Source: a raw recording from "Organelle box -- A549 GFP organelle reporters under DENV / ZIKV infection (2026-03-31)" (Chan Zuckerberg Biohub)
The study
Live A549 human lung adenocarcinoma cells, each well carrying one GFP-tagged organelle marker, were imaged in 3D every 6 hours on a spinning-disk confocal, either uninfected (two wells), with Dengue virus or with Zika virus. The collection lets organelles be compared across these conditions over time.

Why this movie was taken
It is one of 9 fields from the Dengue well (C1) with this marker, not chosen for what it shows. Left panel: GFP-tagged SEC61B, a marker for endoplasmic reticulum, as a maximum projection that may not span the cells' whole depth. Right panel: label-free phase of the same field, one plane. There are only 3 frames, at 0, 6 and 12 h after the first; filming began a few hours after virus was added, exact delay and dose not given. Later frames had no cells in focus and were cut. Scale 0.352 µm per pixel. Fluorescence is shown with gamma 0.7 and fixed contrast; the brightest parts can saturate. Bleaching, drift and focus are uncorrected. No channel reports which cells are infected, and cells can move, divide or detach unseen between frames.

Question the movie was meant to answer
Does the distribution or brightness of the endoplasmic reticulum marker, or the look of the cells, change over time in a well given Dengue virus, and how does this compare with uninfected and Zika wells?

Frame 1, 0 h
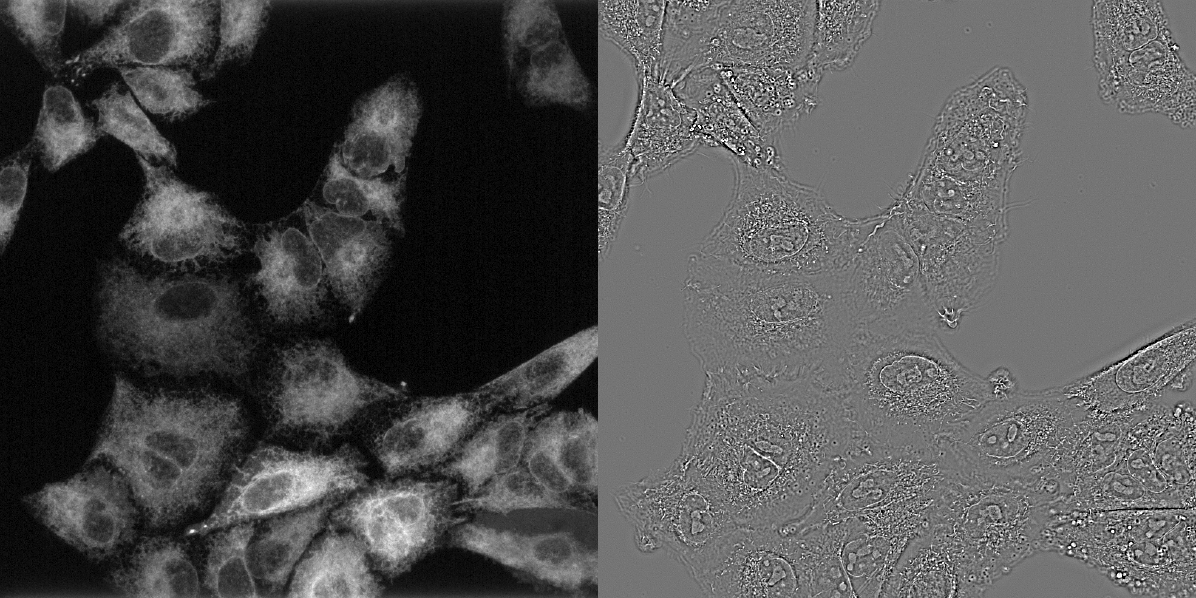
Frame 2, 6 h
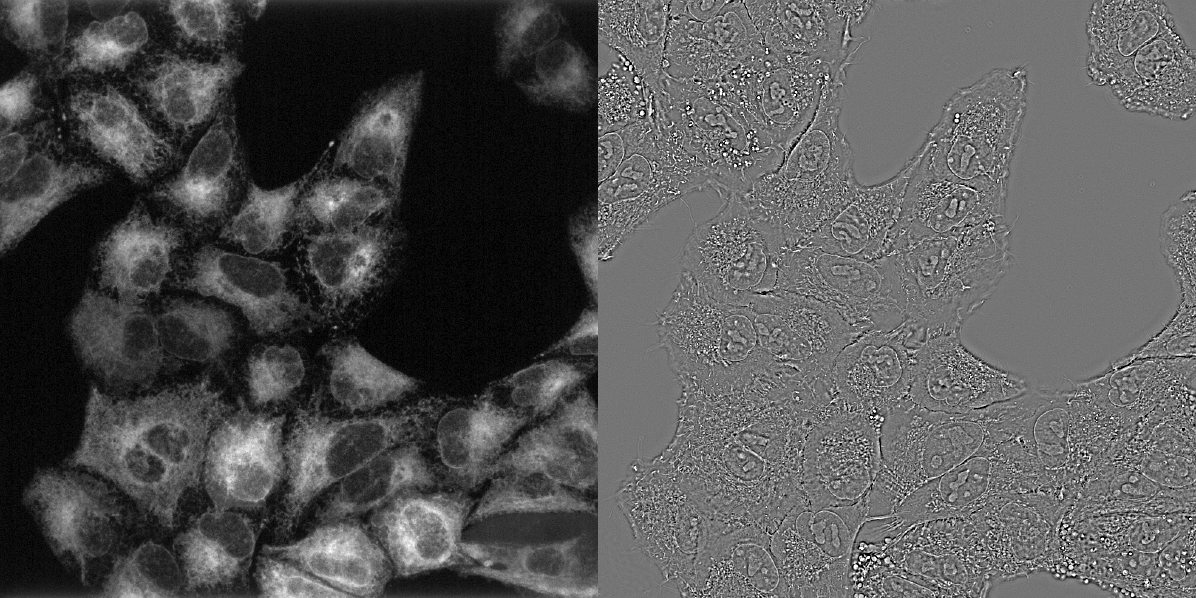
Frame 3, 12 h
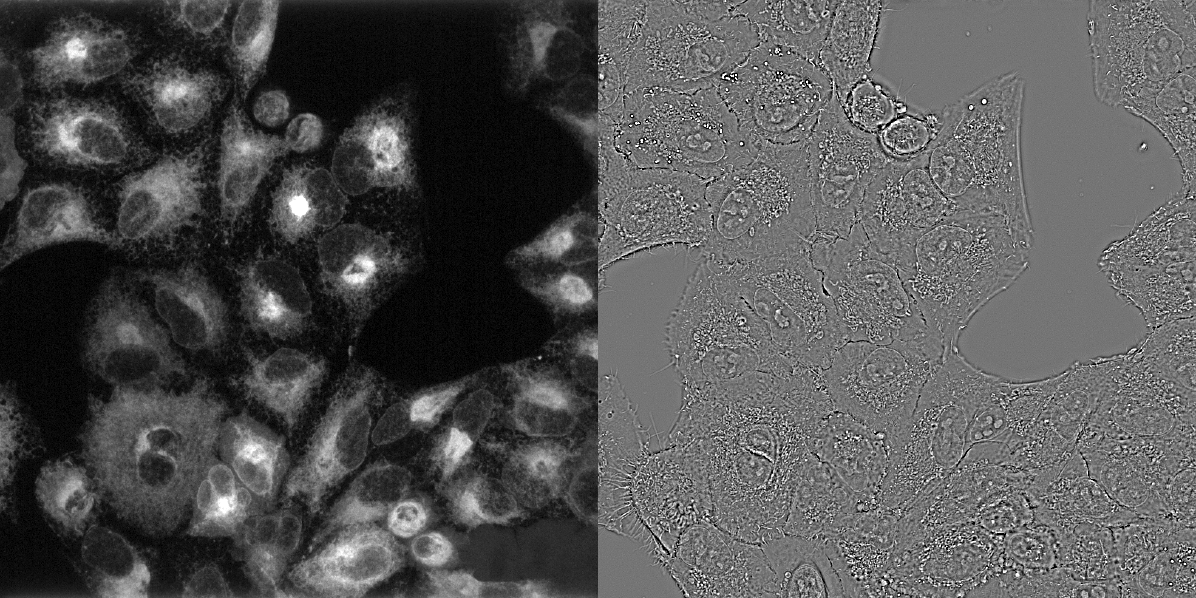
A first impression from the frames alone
ER packs into one compact mass beside the nucleus, mostly between 6 and 12 h. Seen: ER is diffuse at 0 h, modestly gathered in some cells at 6 h, and forms a very bright mass in many cells at 12 h, usually one per cell, while the cells stay flat and keep nuclear rims. Earlier notes record diffuse ER in uninfected fields at this time and an unchanged mean signal, so redistribution is more likely than new marker. Known: Dengue remodels ER near the nucleus. Inference: the masses are virus-induced. GFP-driven stacking of ER (organised smooth ER) made worse by infection remains a rival explanation.

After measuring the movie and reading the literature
Dengue-exposed cells gather ER beside the nucleus
In all three fields examined of a well given Dengue virus, many cells gathered part of their endoplasmic reticulum into a bright clump beside the nucleus, mostly between 6 and 12 hours of filming; a Zika field did the same and two uninfected fields did not, which matches published flavivirus replication compartments.

The decisive tests for a viral cause cannot be run here: no virus label, no electron microscopy, no untagged ER marker, and one well per virus. What can be tested is whether the ER change is real and confined to virus wells, and it is in the fields sampled.

In the main Dengue field the SEC61B-labelled ER is spread through the cytoplasm at 0 h, mildly gathered in some cells at 6 h, and condensed beside the nucleus in many cells at 12 h. A detector for compact patches above 2.5 times the local cell mean found 0, 3 and 15 masses. By eye about 16 of about 37 cells carry a clear mass at 12 h; the detector misses some ring-shaped ones. Masses have a median area near 29 square micrometres and hold about 6% of cell fluorescence; blurring does not remove them.

Masses appear in 2 of 2 other Dengue fields (23 and 24 at 12 h) and 1 of 1 Zika field (11), and in 0 of 2 uninfected fields at 6 to 18 h. Masked scoring of shuffled 12 h tiles agreed: 12 of 12 Dengue, 4 of 4 Zika, 0 of 8 uninfected, though I had seen the fields before.

Some measurements limit the reading. Uninfected cells also have a brighter side of ER beside the nucleus, giving up to 13 hits at a looser threshold. Mean signal per cell area does not rise, but it drifts down in uninfected fields as well, so redistribution is compatible and not proven. One Dengue field declines from 23 to 15 masses by 18 h. Maximum projection may sharpen contrast where ER is thick, but uninfected fields were projected in the same way.

The best explanation is the flavivirus main replication compartment. The nearest paper I opened, PMC10754076, shows Zika gathering ER into bright perinuclear masses with viral proteins and dsRNA in live HeLa cells and states the same for Dengue. PMC7708840 shows a dense central ER in Zika-infected cells with Sec61beta-GFP and with a monomeric luminal reporter, which weakens, without excluding, tag-driven stacking. PMC9640912 shows perinuclear ER signal rising in live Dengue infection.

What is seen is ER condensation; that the masses contain replication machinery is inferred. What is left as new is the cell line and marker combination. Three cells hint that masses grow at a pre-existing ring, too few and too sparsely sampled to claim. The finding is a solid positive control and already known.

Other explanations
1) GFP-tag-driven stacked ER (OSER) triggered or worsened by infection, about 9% as the main cause. For: weak interactions of fluorescent tags on Sec61 fusions have been proposed to cause OSER; tag type and expression level are not given. Against: 0 of 2 uninfected fields with the same marker show it at 6-18 h; Zika in U87 cells gives a dense central ER with a monomeric luminal reporter as well as Sec61beta-GFP. Not separable here for infected cells. 2) General ER stress or cytopathic collapse, about 3%. For: Zika cells later turn hazy with peripheral blobs. Against: Dengue cells at 12 h stay spread with peripheral network. 3) Well effect, focus, crowding or projection, about 3%. Against: uninfected fields reach similar or higher cell cover without masses, blur does not remove or create more than one hit, uninfected wells have the same projection. For: only one well per virus; raw z-stacks not available. 4) Ordinary juxtanuclear ER polarity: real in uninfected cells and explains some 2.0x hits (13 in uninf2_1 at 12 h), but none is a compact 2.5x mass at 6-18 h.

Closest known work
Nearest opened: PMC10754076 (passages). Same: live ER marker shows flavivirus gathering ER into large bright perinuclear 'main replication compartments' with NS proteins and dsRNA; >80% of Zika-infected HeLa cells at 32 hpi, rising from 16 hpi; Dengue stated to do so too (its Figure S2B-E, not seen). Differs: HeLa, RR-mNeonGreen, mainly Zika, faster super-resolution movies, viral staining. PMC7708840 (passages): Zika in U87 with Sec61beta-GFP or ERmoxGFP, bright crescent of dense ER overlapping dsRNA; fixed, STED. PMC9640912 (passages): live Dengue with an ER reporter, perinuclear ER signal rises and correlates with infection; intensity, not compact masses. PMC3366941 (passages; abstract): early Dengue ER rearrangement and expansion. PMC11915877 (abstract only): JEV NS1 concentrates ER perinuclearly. PMC2737311 (passages): OSER, for the tag rival. Left as new: only the combination A549, SEC61B-GFP and Dengue, live.

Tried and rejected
Blur/focus as cause (15 masses become 18 and 17). Saturation. Crowding (uninfected cover reaches 0.67 and 0.76 without masses). Field-level 98/50 percentile as evidence (3.5 to 4.95 in DENV_0 against 2.9-3.3 uninfected; not specific to masses). GFP loss outside masses as proof of redistribution (uninfected falls too). The 2.0x threshold as a specific detector (13 hits in an uninfected field). Projection: could exaggerate contrast where ER is stacked in depth, and cannot be tested without raw z-stacks; it cannot alone explain the difference from uninfected fields handled alike. Not done: DENV_3, ZIKV_7, uninf1_1 and uninf2_0 were not opened (limit of five); no per-cell segmentation; by-eye cell counts unblinded.

